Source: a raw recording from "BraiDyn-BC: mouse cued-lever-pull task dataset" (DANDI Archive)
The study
25 mice were imaged over 15 sessions while learning to pull a lever for water, to relate cortex-wide activity to movement and to changes in behaviour during learning.

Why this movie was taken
It is one of many recordings, not chosen for its content: an awake, head-fixed, water-restricted female (VG1-GC#52, VGluT1-Cre::Ai162, 115 days), training day 5; 24 of 63 trials rewarded. GCaMP6s in excitatory neurons reports population calcium, imaged through intact skull. Olfactory bulbs top, visual cortex bottom, left hemisphere left. Left panel: blue-excited fluorescence, fixed contrast. Right panel: blue minus violet dF/F, against each pixel's 25th percentile in this clip, -4.9% (black) to +21.8% (white); some vessel signal may remain. 199 frames, 0-59.4 s, about 0.3 s apart, each averaging 9 raw frames, so faster events blur. Spatial scale not recorded. Tones (0.2 s): 3.8 s (pull too short), 10.5 s (missed), 41.4 s (successful); water 41.5 s. Lever pulls: 4.6-5.6, 13.0-14.0, 14.7, 18.5-19.3, 22.9-23.5, 26.8-27.3, 31.2, 35.5-36.4, 41.4-44.4, 44.8-45.0, 45.7-46.0, 48.5-49.0, 51.4-52.0, 55.4-56.1, 58.6-59.4 s. Lick contacts accompany most pulls; longest 41.6-46.0 s.

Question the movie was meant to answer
Does activity across dorsal cortex change around tones, pulls, licks and water, or at other times, and where?

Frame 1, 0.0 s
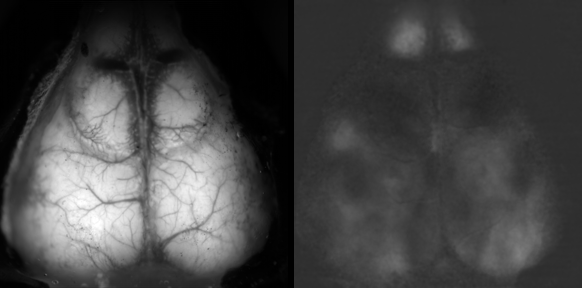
The excitatory neurons of the whole dorsal cortex are on view through the intact skull, with the olfactory bulbs in front, frontal motor areas behind them, then somatosensory cortex, and visual cortex at the back. Spiking opens calcium channels, and GCaMP6s brightens as calcium binds, so each pixel sums the cell bodies and neuropil of many neurons, weighted toward superficial layers and slowed by the sensor's decay of around a second. In other mice, pulling and licking engage motor and somatosensory areas broadly, along with arousal-related activity. The experiment asks whether tones, pulls, licks and water do so in this thirsty, partly trained animal.

No tone or pull has yet occurred, but the cortex is not silent. The olfactory bulbs are the most active, the left more than the right, probably mitral and tufted cells driven by sniffing or odour. Moderate activity occupies right posterior cortex, in and beside visual areas, and right parietal-somatosensory cortex, with a small focus in left lateral cortex, perhaps a face or whisker field. Frontal motor cortex is near its low baseline on both sides. This patchy, asymmetric pattern fits quiet wakefulness with spontaneous activity, although uncorrected blood-volume changes could contribute, and one frame cannot show whether activity is rising or falling.

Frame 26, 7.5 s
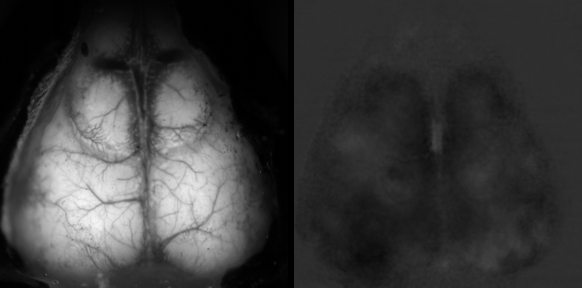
Cortical excitatory neurons pass from local spontaneous activity through frontal and visual events, then a broad bilateral activation around the first listed pull. By 1.2 s, paired foci have appeared in medial parietal-somatosensory cortex, possibly trunk or hindlimb fields; posterior-lateral cortex falls below baseline at 2.4 s. Frontal cortex surges on both sides at 3.0-3.3 s and is already waning at 3.6 s, before the 3.8 s tone, so preparation, arousal or unlisted movement could drive it, but not the cue. At 3.9 s, just after the tone, both visual cortices jump from near baseline to about 7-9%, then subside by 4.5 s. A tone response would fit, since sounds reach visual cortex in other mice largely through small body movements and state changes (PMC9905016), but one pairing cannot exclude coincidence.

During the 4.6-5.6 s pull, activity spans frontal, somatosensory and visual areas, and somatosensory cortex peaks near release. Movement, feedback, licking and arousal probably contribute. At 6.3 s frontal activity has gone while somatosensory and visual patches persist and the olfactory bulbs are active again; by 7.5 s most cortex is at or below baseline. The remaining midline streak follows the venous sinus, so it is probably vascular.

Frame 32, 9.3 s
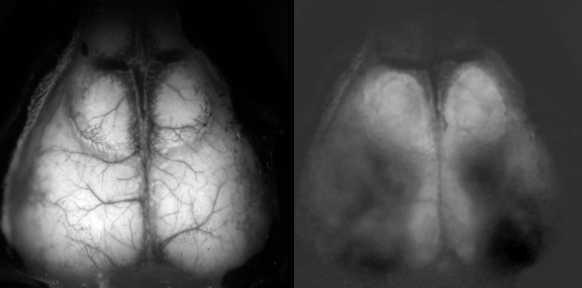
Frontal excitatory neurons launch a second bilateral activation, this time with no listed tone or pull: the last pull ended at 5.6 s and the next tone comes at 10.5 s. Somatosensory and visual areas first fall well below baseline from 7.8 s, while paired medial parietal-somatosensory foci strengthen and then fade. Anterolateral frontal cortex, which includes orofacial and premotor fields in other mice, switches on by 8.7 s. Activity reaches medial frontal cortex by 9.0 s and, by 9.3 s, a medial strip extending back into retrosplenial cortex, while right posterior-lateral cortex remains low.

Frontal cortex was also active before the first pull, so that earlier lead may partly be a recurring internal pattern rather than pull preparation. No lick contact is recorded, and body movement on the load sensor is slightly below the session average, so licking or a large movement is an unlikely cause; whisking, arousal or anticipation remain possible. Its growth within about 0.6 s favours synchronous firing over slow blood-volume change; the posterior dips probably reflect reduced firing, although residual vascular signal could deepen them.

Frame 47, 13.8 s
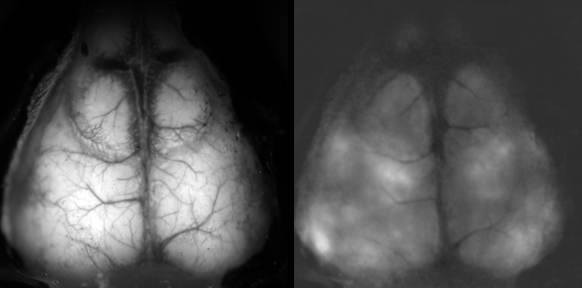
Cortical excitatory neurons leave the unprompted frontal event quickly, then fire a much stronger frontal burst just before the next pull. By 10.2 s frontal activity has collapsed, with left visual cortex still active. At 10.8 s, just after the 10.5 s tone, anterolateral frontal and visual areas are active on both sides. The tone, or an arousal change or orofacial movement it provoked, could be the cause, but the left visual activity preceded it. By 11.4 s the visual centres have dipped, while paired medial parietal-somatosensory fields stay low through 12.3 s.

At 12.6 s, before the pull and licks listed from 13.0 s, frontal cortex jumps on both sides from baseline to about 15-19%, the strongest frontal response so far, while the medial somatosensory fields remain low. Preparation, orofacial movement or arousal could drive it. During the pull, activity moves into lateral and then medial somatosensory cortex. By 13.8 s frontal activity has weakened, while the left parietal-somatosensory field and a far posterior-lateral left focus are strongly active. Limb and lick feedback probably contributes; the left bias would fit use of the right forelimb, which works the lever. Vessels and sinus darken then, so blood volume probably contributes.

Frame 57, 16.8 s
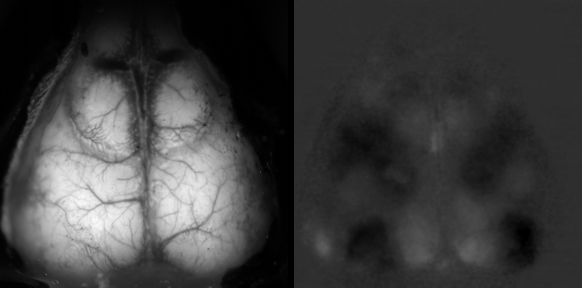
Excitatory activity completes its shift from front to back after the 13.0-14.0 s pull, then fades in stages. By 14.7 s anterolateral frontal cortex is below baseline, while medial parietal-somatosensory fields on both sides, posterior visual areas and the olfactory bulbs are active. Limb and body feedback, sniffing and raised arousal could sustain this. The left somatosensory field stays somewhat stronger and lasts longer than the right, as contralateral feedback from the right forelimb would predict, but both hemispheres respond. The brief 14.7 s pull evokes no fresh frontal activation, so lever movement alone does not guarantee one. Unlike the 13.0 s pull, it has no lick contact, so orofacial movement may matter to the frontal response.

The somatosensory foci then shrink over about 1.5 s, as expected from reduced firing plus slow GCaMP6s decay. Visual areas rise again at 16.2 s, especially on the right, without a listed event. By 16.8 s lateral visual and somatosensory fields are below baseline on both sides, leaving weak medial posterior activity. Such a rapid visual fall suggests a coordinated drop in firing, perhaps deepened by residual vascular signal.

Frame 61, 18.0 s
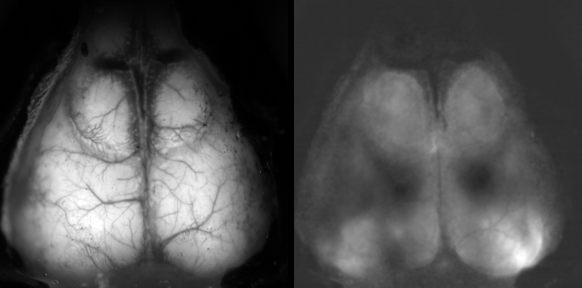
Excitatory neurons in visual cortex swing from a deep trough to strong activation, and most of dorsal cortex joins before the 18.5 s pull. The lateral visual fields bottom out on both sides at 17.1 s and begin to recover by 17.4 s. At 17.7 s the right is strongly active and the left moderately so, while somatosensory cortex is still depressed. Frontal cortex, only weakly raised since 17.1 s, activates broadly at 18.0 s along with midline and retrosplenial areas. Lateral somatosensory cortex recovers by then, leaving paired medial parietal-somatosensory fields low.

Rebound within about 0.6 s favours synchronous firing after shared quiet over blood-volume change. No tone is listed, the first lick contact comes at 18.3 s, and body movement over the preceding 2 s is only half the session average, so arousal, unlisted face or eye movement, or an internal rhythm could drive the visual surge. The broad frontal rise may be pull or lick preparation, but the 9.3 s event shows such rises also occur without either. Here visual cortex surges first, so front-to-back order is not fixed.

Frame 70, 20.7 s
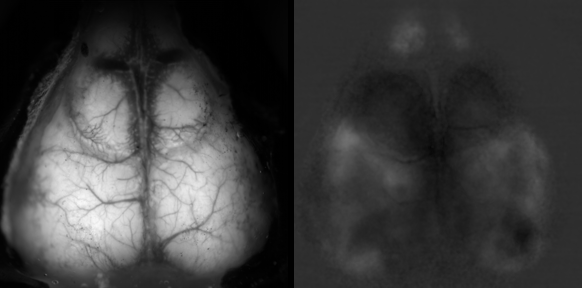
Excitatory activity passes from visual and frontal cortex into the somatosensory fields around the 18.5-19.3 s pull, then subsides. By 18.6 s the visual surge has collapsed, and the medial parietal-somatosensory fields have rebounded from their trough to join a bilateral band reaching into lateral somatosensory cortex. This band peaks at 19.5 s, about when the lever is released, while frontal cortex remains moderately active. Limb, body and mouth feedback probably contributes: the load sensor records the largest body movement of the clip at 18-20 s, and lick contacts last from 18.3 to 18.8 s. The late peak could reflect GCaMP6s summation or continued postural movement.

The same medial fields went from depression to strong activity around the 13.0-14.0 s pull, which supports recruitment by movement, although rebound from quiet could also contribute. The olfactory bulbs become active from 19.5 s, perhaps as sniffing resumes. Frontal activity collapses by 20.4 s and is below baseline by 20.7 s, with weak somatosensory patches outlasting it and a right lateral visual focus depressed. Darkened sinus and veins suggest that blood volume deepens some of this decline.

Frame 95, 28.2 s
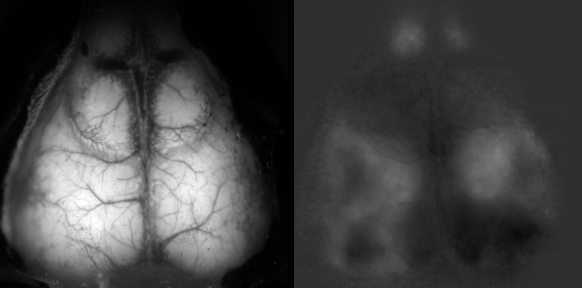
Excitatory neurons run through two similar cycles around the 22.9-23.5 and 26.8-27.3 s pulls, with no tone or water. Each time, somatosensory cortex falls far below baseline on both sides, deepest about 0.7 s before the pull (22.2 and 26.1 s), and its medial fields are still low 0.4 s before it. Frontal cortex leads the recovery: it begins to rise at 22.5 and 26.4 s and peaks essentially at pull onset (22.8 and 26.7 s). The somatosensory band follows and peaks 0.2-0.3 s after release, probably through limb and mouth feedback. By 24.6 s the first response has faded to baseline; at 28.2 s the second still leaves moderate somatosensory activity.

The trough could be pre-movement quiet, but the roughly 4 s spacing also fits a slow state rhythm that biases when the mouse pulls. In other mice, an inhibitory phase precedes self-initiated lever pulls, which cluster at particular phases of slow cortical oscillations (PMC9671502). Visual cortex is less tied to this cycle: its lateral fields are active in the first trough but depressed in the second, and the right is depressed again at 28.2 s. The olfactory bulbs are quiet in both troughs and active after both pulls, perhaps reflecting sniffing.

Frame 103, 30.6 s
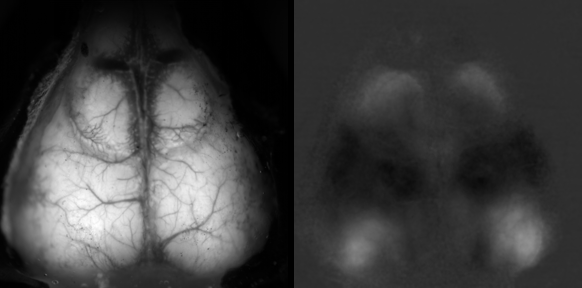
Excitatory neurons enter another deep somatosensory trough, then visual cortex surges on both sides before the 31.2 s pull. The post-pull somatosensory activity is fading at 28.5 s and largely gone by 29.1 s, along with the olfactory bulb activity. The paired medial parietal-somatosensory fields are far below baseline by 29.7 s, about 4 s after the previous trough. This supports a recurring state cycle that may bias when the mouse pulls, although pre-movement quiet remains possible.

The two visual cortices first disagree: the left is active at 29.4-30.0 s while the right reaches its deepest depression, so their drive is not always shared. Anterolateral frontal cortex rises weakly on both sides at 30.0 s, before any bilateral visual change. By 30.3 s the right visual field is recovering. At 30.6 s both visual fields are clearly active, the right more so, while somatosensory cortex stays depressed.

The jump within about 0.3 s, like the 17.7 s surge, favours synchronous firing, perhaps from arousal, eye movement or rebound; no tone or lick contact is listed.

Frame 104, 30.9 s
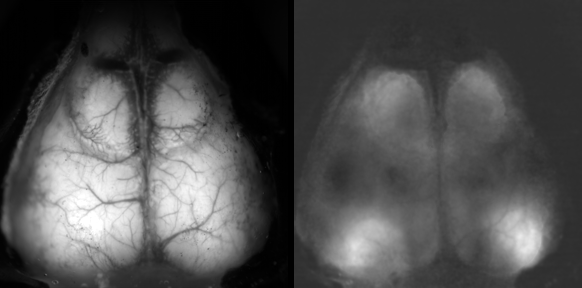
Excitatory neurons across most of dorsal cortex now join the visual surge, just before the listed 31.2 s pull. Both visual fields roughly double their activity, and frontal activity spreads from its weak anterolateral start into medial frontal cortex and back along the midline into retrosplenial cortex. Somatosensory cortex climbs out of its trough, leaving a left lateral focus and the small paired medial fields lowest. The olfactory bulbs remain quiet.

The order resembles the 17.7-18.0 s event: a weak anterolateral frontal rise, then the visual surge, then broad frontal and midline activity, with somatosensory cortex last. Two such sequences shortly before pulls suggest a shared brain-state change, probably in arousal, that favours movement. Pull preparation could add to the frontal rise, and since this frame averages about 0.3 s, it may touch the pull's start. The tissue brightens while the midline sinus stays comparatively dark, which favours neuronal calcium over blood-volume change.

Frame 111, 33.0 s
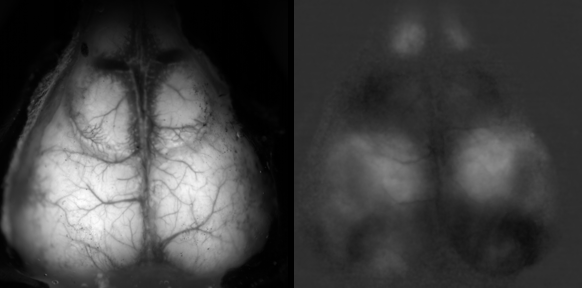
Excitatory activity moves from visual cortex into the somatosensory fields around the brief 31.2 s pull, then subsides. The visual surge largely collapses by 31.2 s while frontal and somatosensory cortex become diffusely active. The medial parietal-somatosensory fields, recently in their trough, rise by 31.5 s and form a strong bilateral band by 31.8 s, stronger on the left. It peaks about 0.9 s after the pull, and by 32.7 s the right is slightly stronger, so activity outlasts the pull and the side bias reverses. Limb or body feedback, licking and slow sensor decay could sustain it.

Frontal activity fades by 32.4 s as the olfactory bulbs become active, perhaps with sniffing. By 33.0 s lateral frontal cortex and the right visual field are below baseline. A brief pull accompanied by the whole sequence, unlike the one at 14.7 s, suggests that pull duration matters less than state or licking: a lick contact at 31.5 s accompanies this pull, and none the earlier one.

The visual collapse within about 0.3 s is fast for GCaMP6s decay, and the sinus briefly brightens then, so blood volume or brain movement may have sharpened it.

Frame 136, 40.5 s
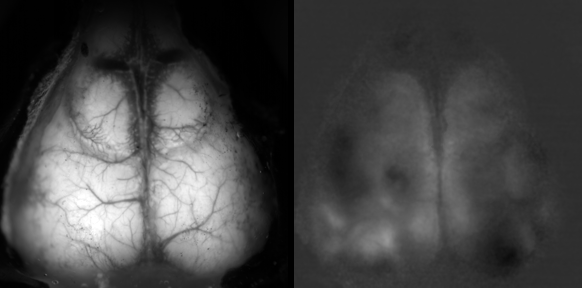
Cortical excitatory neurons run another quiet-to-active cycle around the 35.5-36.4 s pull, then settle into a weaker, patchier state. Frontal and lateral posterior cortex are below baseline at 34.2 s, when a left parietal-somatosensory focus briefly reappears. Anterolateral frontal cortex rises by 34.8 s, and at 35.1 s, 0.4 s before the pull, both visual cortices surge to about 11-13% alongside it. By 35.4 s the visual surge has halved while both anterolateral frontal fields strengthen; somatosensory cortex is still low. Opposite changes in neighbouring areas argue against one global blood-volume signal; motor preparation, orofacial movement or arousal could drive the sequence, the third visual-frontal surge before a pull. By 36.3 s the somatosensory fields have rebounded into a bilateral band, probably through limb or mouth feedback.

Frontal activity is gone at 38.1 s, with midline retrosplenial cortex depressed. Visual cortex recovers on both sides by 39.0 s, but at 40.5 s the left is active and the right depressed, as at 29.4-30.0 s. Medial frontal and retrosplenial cortex rise before the 41.4 s tone. The longer gap before the next pull weakens the case for a fixed 4 s rhythm.

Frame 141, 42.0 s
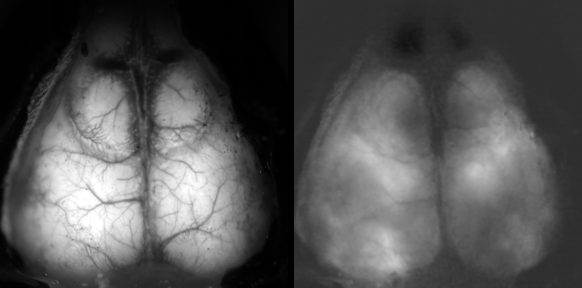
Excitatory neurons in somatosensory cortex, already rising, activate strongly on both sides as the mouse makes its rewarded pull. From 40.8 to 41.1 s the left visual focus and retrosplenial cortex are active, especially on the left, and medial somatosensory cortex reaches about 5%, while right visual cortex stays near baseline. The tone and pull are listed together at 41.4 s, too close for an ordinary reaction to the cue, so the movement was probably already under way. Activity rises diffusely then, and concentrates by 41.7 s in a bilateral somatosensory band that extends into lateral frontal cortex by 42.0 s. Limb and mouth feedback probably drives it, but pull, tone, water and licking are too close together to separate. Similar bands followed unrewarded pulls, so water is not required.

By 42.0 s medial frontal cortex has dimmed beside active lateral frontal fields, which would fit orofacial more than general motor drive. Right visual cortex has recovered, whereas the olfactory bulbs fall below baseline, perhaps because licking alters sniffing. Brief brightening along the sinus suggests brain movement or blood-volume change. No strong visual–frontal surge precedes this pull, so that sequence is not a prerequisite.

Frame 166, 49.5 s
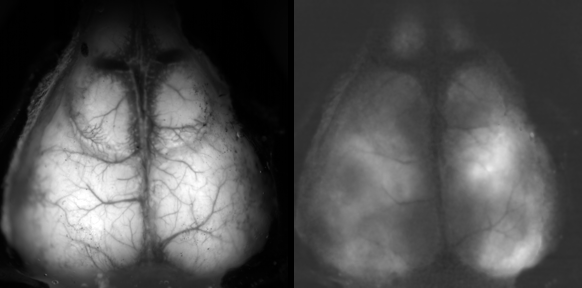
Excitatory neurons in somatosensory cortex build up their activity through the long reward-licking bout, then decline over about 2 s when it ends. The bilateral band has separated into medial and more lateral foci by 43.2 s, holds roughly steady to 45.0 s, then jumps at 45.6 s to the strongest somatosensory response so far, reaching the display ceiling while frontal cortex stays modest. The jump coincides with the 45.7 s pull; drive is probably renewed by tongue, limb and posture feedback, and reward-related arousal could add to it. The olfactory bulbs fall deepest at 42.6 s but recover by 43.8 s with licking still under way, so licking alone does not suppress them.

Right visual cortex climbs from 45.9 s, before the last lick, and dominates from 47.1 to 48.6 s, with the left weaker. The somatosensory band, still moderate at 47.1 s, is weak by 48.3 s, when frontal and midline cortex are low. During the unrewarded 48.5-49.0 s pull, somatosensory cortex rebounds: the right nearly matches its reward-bout level, the left reaches only about half. This ipsilateral bias is not what right-forelimb feedback alone would predict.

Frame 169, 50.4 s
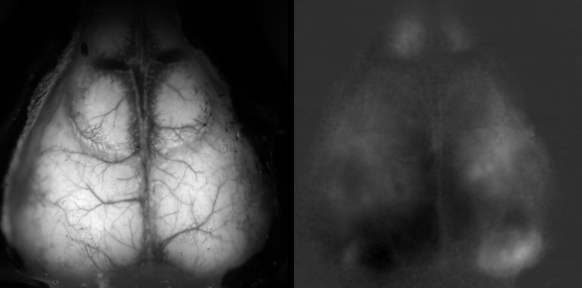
Excitatory neurons now quieten after the 48.5-49.0 s pull, but the two hemispheres do so unequally. The somatosensory fields fade steadily over 0.9 s, at a pace that fits reduced firing plus GCaMP6s decay, and the stronger right field outlasts the left. Medial posterior cortex, including retrosplenial areas, drops below baseline on both sides. The left visual field falls with it, from moderately active at 49.5 s to deeply depressed at 50.4 s, leaving only a faint lateral focus. Right visual cortex dims but stays clearly active, and the olfactory bulbs remain active, perhaps with continued sniffing.

This reverses the left-active, right-depressed visual pattern of 29.4-29.7 and 40.5 s, so neither hemisphere is permanently favoured. Unequal visual input, eye movement or local spontaneous activity could separate them. The asymmetry argues against a global blood-volume change, although local vascular signal may deepen the trough. The quiet comes about 1 s before the next pull, as in earlier cycles, but is now centred on left visual and retrosplenial rather than somatosensory cortex.

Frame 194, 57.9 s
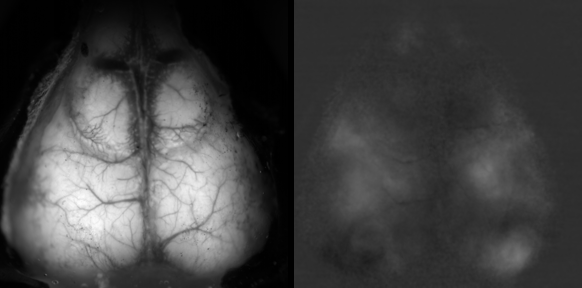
Excitatory neurons in frontal and somatosensory cortex go through two more active cycles with the 51.4-52.0 and 55.4-56.1 s pulls, without tone or water. Both areas become active together on both sides as each pull starts (51.6 and 55.5 s), without the frontal lead of earlier cycles, and frontal cortex reaches only about 5%. The somatosensory band, stronger on the right, peaks within about 0.3 s of release (52.2-52.5 and 56.1-56.4 s), then fades. Limb and mouth feedback with GCaMP6s summation could explain the timing. The olfactory bulbs are weak or quiet during both pulls and active after them, which strengthens the link to post-pull sniffing, still unmeasured.

Before the 51.4 s pull the left medial somatosensory field dips while the right does not; before the 55.4 s pull both stay above baseline, so a somatosensory trough is not required before a pull. Right visual cortex recovers by 54.0 s while the left stays low, falls at 55.2 s, then both are active together at 55.8-56.1 s before the right again outlasts the left; their unequal drive is therefore intermittent. The bright sinus at 51.6 s is probably movement or blood volume.

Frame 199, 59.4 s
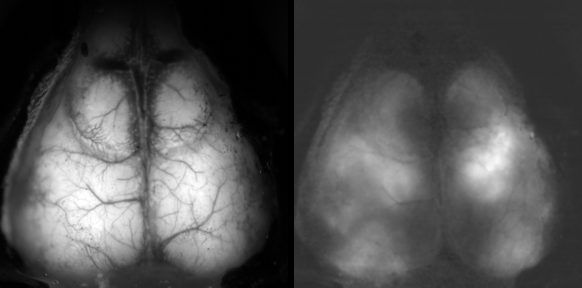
Excitatory neurons in somatosensory cortex mount a strong, right-biased response during the last pull (58.6-59.4 s), again without tone or water. Activity first ebbs at 58.2 s, including in the right visual field, without a deep somatosensory trough. The right somatosensory focus starts to strengthen by 58.5 s, around pull onset. By 58.8 s both somatosensory fields are active, and both keep climbing to 59.4 s, the right to about 18% and the left to about 13%, with the right spreading anterolaterally. Limb, posture or mouth feedback probably drives this. The lever is worked by the right forelimb, whose feedback should favour the left hemisphere, so the right bias points to other body parts, posture or state.

Anterior frontal cortex rises only moderately, and with somatosensory cortex rather than before it, so a frontal lead is not required. Medial frontal and retrosplenial areas stay low, and the olfactory bulbs are quiet during the pull, as in earlier cycles. The left visual field recovers to match the right, as it did during the previous pull. The sinus and a posterior vein brighten only briefly, so movement or blood volume cannot easily explain the sustained rise.

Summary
Excitatory neurons of the dorsal cortex alternated between quiet and coordinated activity, reported by GCaMP6s as population calcium with a lag of about a second. In the cycles up to the 31.2 s pull, medial somatosensory cortex fell below baseline on both sides about every 4 s (17.7, 22.2, 26.1, 29.7 s). Frontal cortex, sometimes joined or preceded by a visual surge (17.7, 30.6, 35.1 s), rose before or at pull onset (12.6, 18.0, 26.7, 30.9, 35.1 s). Medial parietal-somatosensory fields followed as a bilateral band, usually peaking within about 0.4 s of release (19.5, 23.7, 52.2 s). Limb, mouth and posture feedback probably drove this band. Activity then faded over one to two seconds, usually as the olfactory bulbs became active.

Around the only reward (41.5 s), the somatosensory band formed by 41.7 s, peaked at 45.6 s during licking, and declined by 48.3 s. From the 41.4 s pull onward the pattern changed: no frontal lead preceded the pulls, later frontal responses stayed near 5%, and somatosensory troughs were shallow or absent, with a right bias from 48.6 s. A frontal event at 9.3 s had no listed tone, pull or lick, and the 14.7 s pull, which had no lick contact, evoked no fresh frontal activity. Internal state, probably arousal, seems to shape responses alongside movement.

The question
The movie answers partly. Activity clearly changes around most pulls and their licks: frontal cortex before or at pull onset in the earlier cycles (12.6, 26.7, 35.1 s), and somatosensory cortex during the pull, usually strongest near release (19.5, 56.1 s). It also changes at other times: frontal cortex at 9.3 s without a listed event, and visual cortex before pulls at 17.7, 30.6 and 35.1 s.

Tones and water are not resolved. Both tones without a simultaneous pull were followed within about 0.3 s by a bilateral visual rise (3.9 and 10.8 s), but similar rises occur without tones, and two pairings are too few. In a recording of another mouse from the same dataset, visual and other posterior cortex rose reliably after tones, so a tone effect deserves testing. At 41.4-42.0 s tone, pull, water and licking coincide. Pulls and licks also mostly overlap, so their contributions cannot be separated.

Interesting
First, somatosensory cortex is depressed while visual and anterolateral frontal cortex are active (30.6 and 35.1 s; similar at 17.7 s for visual cortex). This could be a brain state that precedes movement, or rebound from shared quiet; in other mice, an inhibitory phase precedes self-initiated lever pulls, which favour particular phases of slow oscillations (PMC9671502). I am confident of the opposed pattern, but not of its cause, nor of why it lapses later. Pupil and face video, aligned to many pulls and to spontaneous events without pulls, would test it.

Second, left and right visual cortex sometimes oppose each other: left active at 29.4-30.0 and 40.5 s, right dominant at 47.1-48.6 and 50.4 s. Unequal visual input or local spontaneous activity could cause this. The asymmetry is clear, its source unknown. Eye tracking and recording in darkness would separate these.

Third, the olfactory bulbs are usually quiet around pulls and active after them (20.1, 28.2, 37.2, 52.8, 57.0 s), and fall well below baseline at 42.0-42.9 s. The same timing appears in two later sessions of this mouse. Changes in sniffing could explain it, but brain movement and blood volume may contribute at 42 s. Respiration recording, plus calcium-insensitive fluorescence controls, would test it.

